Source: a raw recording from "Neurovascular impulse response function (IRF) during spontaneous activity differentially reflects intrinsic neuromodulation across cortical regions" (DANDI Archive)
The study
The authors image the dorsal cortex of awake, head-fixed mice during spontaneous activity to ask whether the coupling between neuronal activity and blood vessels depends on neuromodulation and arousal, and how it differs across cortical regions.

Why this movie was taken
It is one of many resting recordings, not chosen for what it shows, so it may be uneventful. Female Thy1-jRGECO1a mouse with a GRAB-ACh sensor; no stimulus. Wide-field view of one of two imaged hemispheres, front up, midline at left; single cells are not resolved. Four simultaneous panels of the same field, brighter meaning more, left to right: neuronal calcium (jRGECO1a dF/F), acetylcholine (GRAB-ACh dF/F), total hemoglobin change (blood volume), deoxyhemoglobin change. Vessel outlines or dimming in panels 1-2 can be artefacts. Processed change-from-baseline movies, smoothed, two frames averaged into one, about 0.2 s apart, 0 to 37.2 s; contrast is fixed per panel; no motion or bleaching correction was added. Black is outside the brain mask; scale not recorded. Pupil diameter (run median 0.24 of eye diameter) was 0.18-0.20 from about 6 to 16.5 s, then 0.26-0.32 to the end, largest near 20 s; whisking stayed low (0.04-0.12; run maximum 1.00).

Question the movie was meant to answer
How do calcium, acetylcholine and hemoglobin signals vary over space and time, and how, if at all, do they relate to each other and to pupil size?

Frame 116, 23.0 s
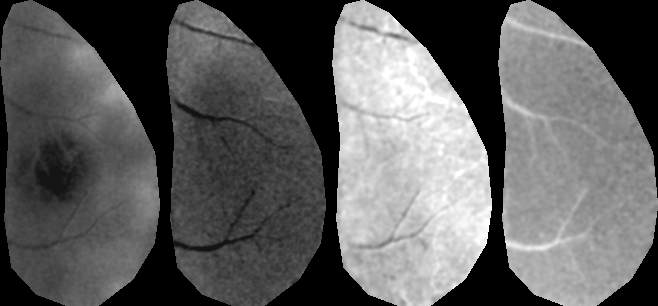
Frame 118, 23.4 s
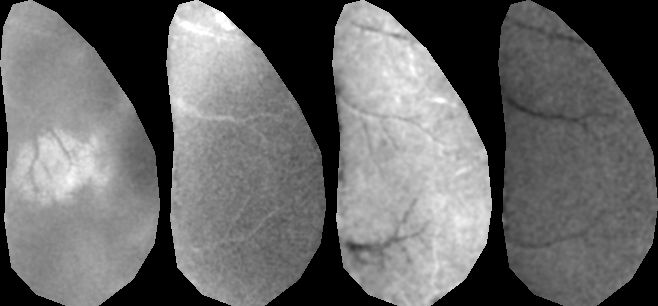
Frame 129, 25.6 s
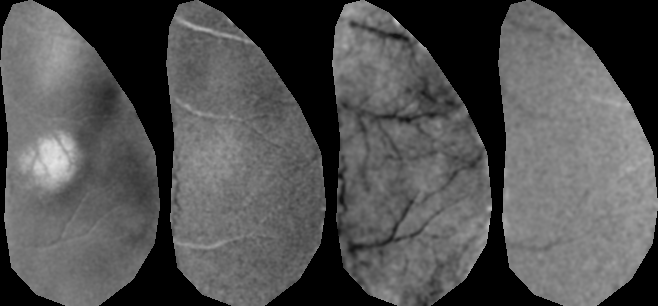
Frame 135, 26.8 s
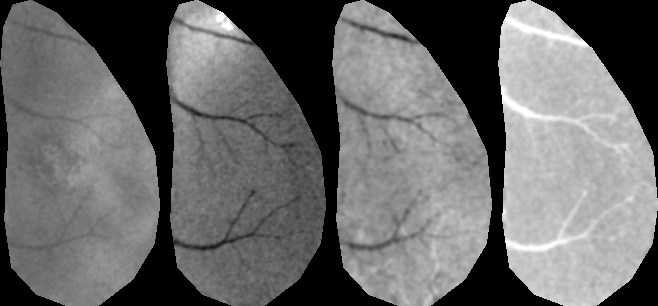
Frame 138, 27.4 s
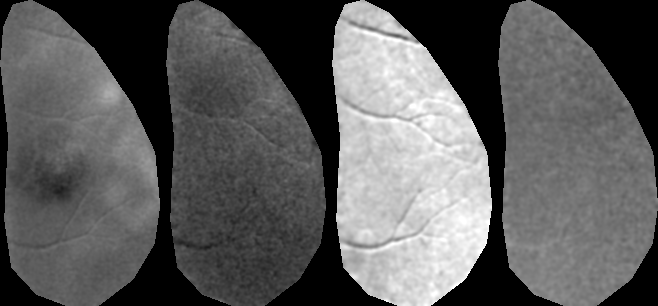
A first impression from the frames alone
The vascular swing seems to lead limb firing: deoxyhemoglobin peak with a first acetylcholine surge, refilling over silent limb neurons, then a limb burst with a second surge. Seen, using event times from the notes: deoxyhemoglobin peaks near 22.4, 26.4, 30.6 and 35.8 s are followed by limb bursts at 23.4, 28.0, 32.0 and 37.0 s, a lead of about 1.0-1.6 s. Acetylcholine rises near each deoxyhemoglobin peak while limb firing is weak (22.4, 26.2, 30.4 s, weakly 35.6 s), then again with each burst. Limb neurons are silent during much of each refilling (23.0, 27.4, 30.8 and 36.0 s). Established: neurovascular coupling predicts the reverse order, neurons first. Inference: a slow body or brainstem rhythm (breathing, blood pressure, ultraslow arousal) may pace both vessels and limb excitability, or the vessels may influence neurons. Against it: bursts at 25.0 and 33.6 s do not fit, and there are only about four cycles.

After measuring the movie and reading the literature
Acetylcholine surges slightly precede blood-oxygen turning points
In one mouse at rest, blood-oxygen swings look as if they come before bursts of limb-area activity, but in 10 of 11 swings an acetylcholine surge began just before the turning point, so a vessels-first order is not shown, although what starts each swing is not settled.

What speaks against a simple answer comes first. Blood volume is already falling and deoxyhemoglobin already rising before all four first acetylcholine surges. My earlier statement that there is no vascular change before surges was an average of opposite trends and is withdrawn. Respiration, blood pressure and body movement, which could identify what starts each swing, are not available.

The first reader's times are right in four of four listed cycles. Deoxyhemoglobin peaks at 22.6, 26.4, 30.6 and 35.8 s, limb bursts follow, acetylcholine comes in pairs, and limb calcium is low during refilling. The regularity is weak: 5-17% of time shifts match it. Limb activity also rises at two of four first surges.

The vessels-first inference is not supported. In this clip an acetylcholine onset falls 0.2-0.6 s before 10 of 11 deoxyhemoglobin peaks, against 30% by chance, across thresholds. It recurs in another run of this mouse (5 of 9), but not in a second mouse (0 of 5) or a third run of this mouse with few surges (0 of 5); two movies could not be tested. This shows that the turn, not the preceding rise, follows a surge. An onset is compared with a peak, and the lead is only one to three samples long.

Where does the earlier rise come from? In three of four cycles most of it is predicted, in held-out time, from earlier neural activity, as expected of an undershoot after the previous event. The cycle at 30.2 s is not, and the fall of blood volume is mostly underpredicted. Past neural signals predict deoxyhemoglobin here (R2 0.61; future -0.37), yet in another run of this mouse future signals predict blood better. Vascular history adds nothing to limb prediction in main or that run, but the test detects only a strong implanted drive, so this excludes little.

In the other movies, a separate early blood-volume peak appears in one of five, near threshold, with a shoulder in a second; three of five show blood volume lagging limb calcium.

After acetylcholine onsets, blood volume on average dips within 0.2 s, mainly in draining veins and at the midline, then rises, in three movies from two mice. Singly, it rises in 13 of 18 events. The dip is not limb-shaped, which argues against fluorescence leakage; motion remains possible. The nearest opened paper reports a fast draining-vein drop before hyperemia at locomotion onset (PMC11931294); fidgets are known to drive spontaneous hemodynamics (PMC8802326). The source abstract reports weak calcium-to-blood prediction at high arousal; its paper was not found.

I favour paired arousal events with ordinary coupling (about 60%), with a shared body or noradrenergic rhythm the main rival (about 25%). Full runs with respiration, movement and pressure would decide.

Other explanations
(1) A shared slow rhythm (breathing, blood pressure, noradrenergic constriction) acts on vessels and cortex: about 25%. FOR: HbT falls and HbR rises before 4/4 first surges; one rise unexplained by neural history; hemisphere-wide, about 4 s spacing for three cycles; rec_16123988 prediction runs the wrong way for simple coupling; respiration alters brain oxygenation in awake mice (PMC8802326). AGAINST: no consistent vascular trend before the 7 early onsets; irregular bursts; 4-5 cycles. Respiration and pressure are not available.
(2) Vessels drive limb neurons: about 3%. Vascular history added nothing to limb prediction in main (p=0.24) or rec_16123988 (p=0.76). This is weak evidence: with an implanted vascular drive the test detected strengths of 1.0 and 1.5 SD but missed 0.5 SD, so a small drive is not excluded. Two of 12 tests elsewhere gave p of 0.01 or less, uncorrected (rec_16124030 limb, rec_16124008 ACh). A shorter-history test had shown Hb helping ACh prediction in main, rec_16123988, rec_16123991 and rec_16124008, and limb prediction in rec_16123991, 16124030 and 16124008.
(3) Artefact for part: about 7%. Against fluorescence leakage: the fast HbT dip is not limb-shaped (limb -0.38, rest -0.41, veins -0.56 uM). Against hemoglobin contamination of ACh: surges are frontomedial and abrupt, HbR global and smooth. Brain motion is not excluded.
(4) Chance alignment of 4-5 cycles: about 5% as the whole account; shift p 0.05-0.17.

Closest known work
Nearest, opened in passages: PMC11931294 (Eyre 2025). At locomotion onset in awake mice HbT in a large draining vein drops fast, before HbT rises in barrel-cortex vessels. Same: early venous drop, then rise. Differs: locomotion-triggered, no neural or ACh recording. Left as possibly new: a similar dip and rise aligned to ACh surges in resting recordings (3 movies, 2 mice), and ACh onset just before HbR turning points (2 runs, 1 mouse).
PMC8802326 (opened in passages): fidgets drive much of spontaneous hemodynamics; respiration and intracranial pressure also matter, the latter rising before locomotion. No ACh imaging in passages read.
PMC4922613 (opened in passages; Pisauro 2016): global hemodynamic fluctuations correlate with pupil; no calcium or ACh in passages read.
PMC11177117 (opened in passages): jRGECO1a, GRAB-ACh and hemoglobin imaging; spontaneous Ca and ACh correlate; 3-9% jRGECO1a crosstalk into green.
Not opened, search abstracts only: PMC12604857, PMC11023696, PMC12715225, PMC10592480; none of the abstracts shown reports this order.

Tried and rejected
Duplicates and saturation: none. Vascular lead as a general rule: 3 of 5 other movies show clear lag. 'No vascular change before ACh surges': my own earlier claim, withdrawn as an average of opposite trends. Short-history prediction tests favouring Hb: not reproduced in main or rec_16123988 with longer history, lag exclusion and cross-validation, but that test has low power. Limb-shaped leakage into HbT: not seen. Vessel-gradient motion index: inconclusive. ACh-before-HbR-peak in a second mouse: not found. Burst at 25.0 s did not pass the onset threshold. Not possible here: respiration, blood pressure, body movement, full runs, raw frames.
Processing: 2-frame averaging gives 0.2 s samples, so leads of 0.2 s are at the resolution limit; leads of 0.4 s (most peaks) are above it. Onset marking uses a 0.4 s difference, so onsets are uncertain by about one frame. Event onsets are compared with vascular peaks, which favours the event as earlier. The clip comes from the half of the run with most pupil variation, and the reader chose cycles after seeing them. Hemoglobin correction of ACh could mix channels.

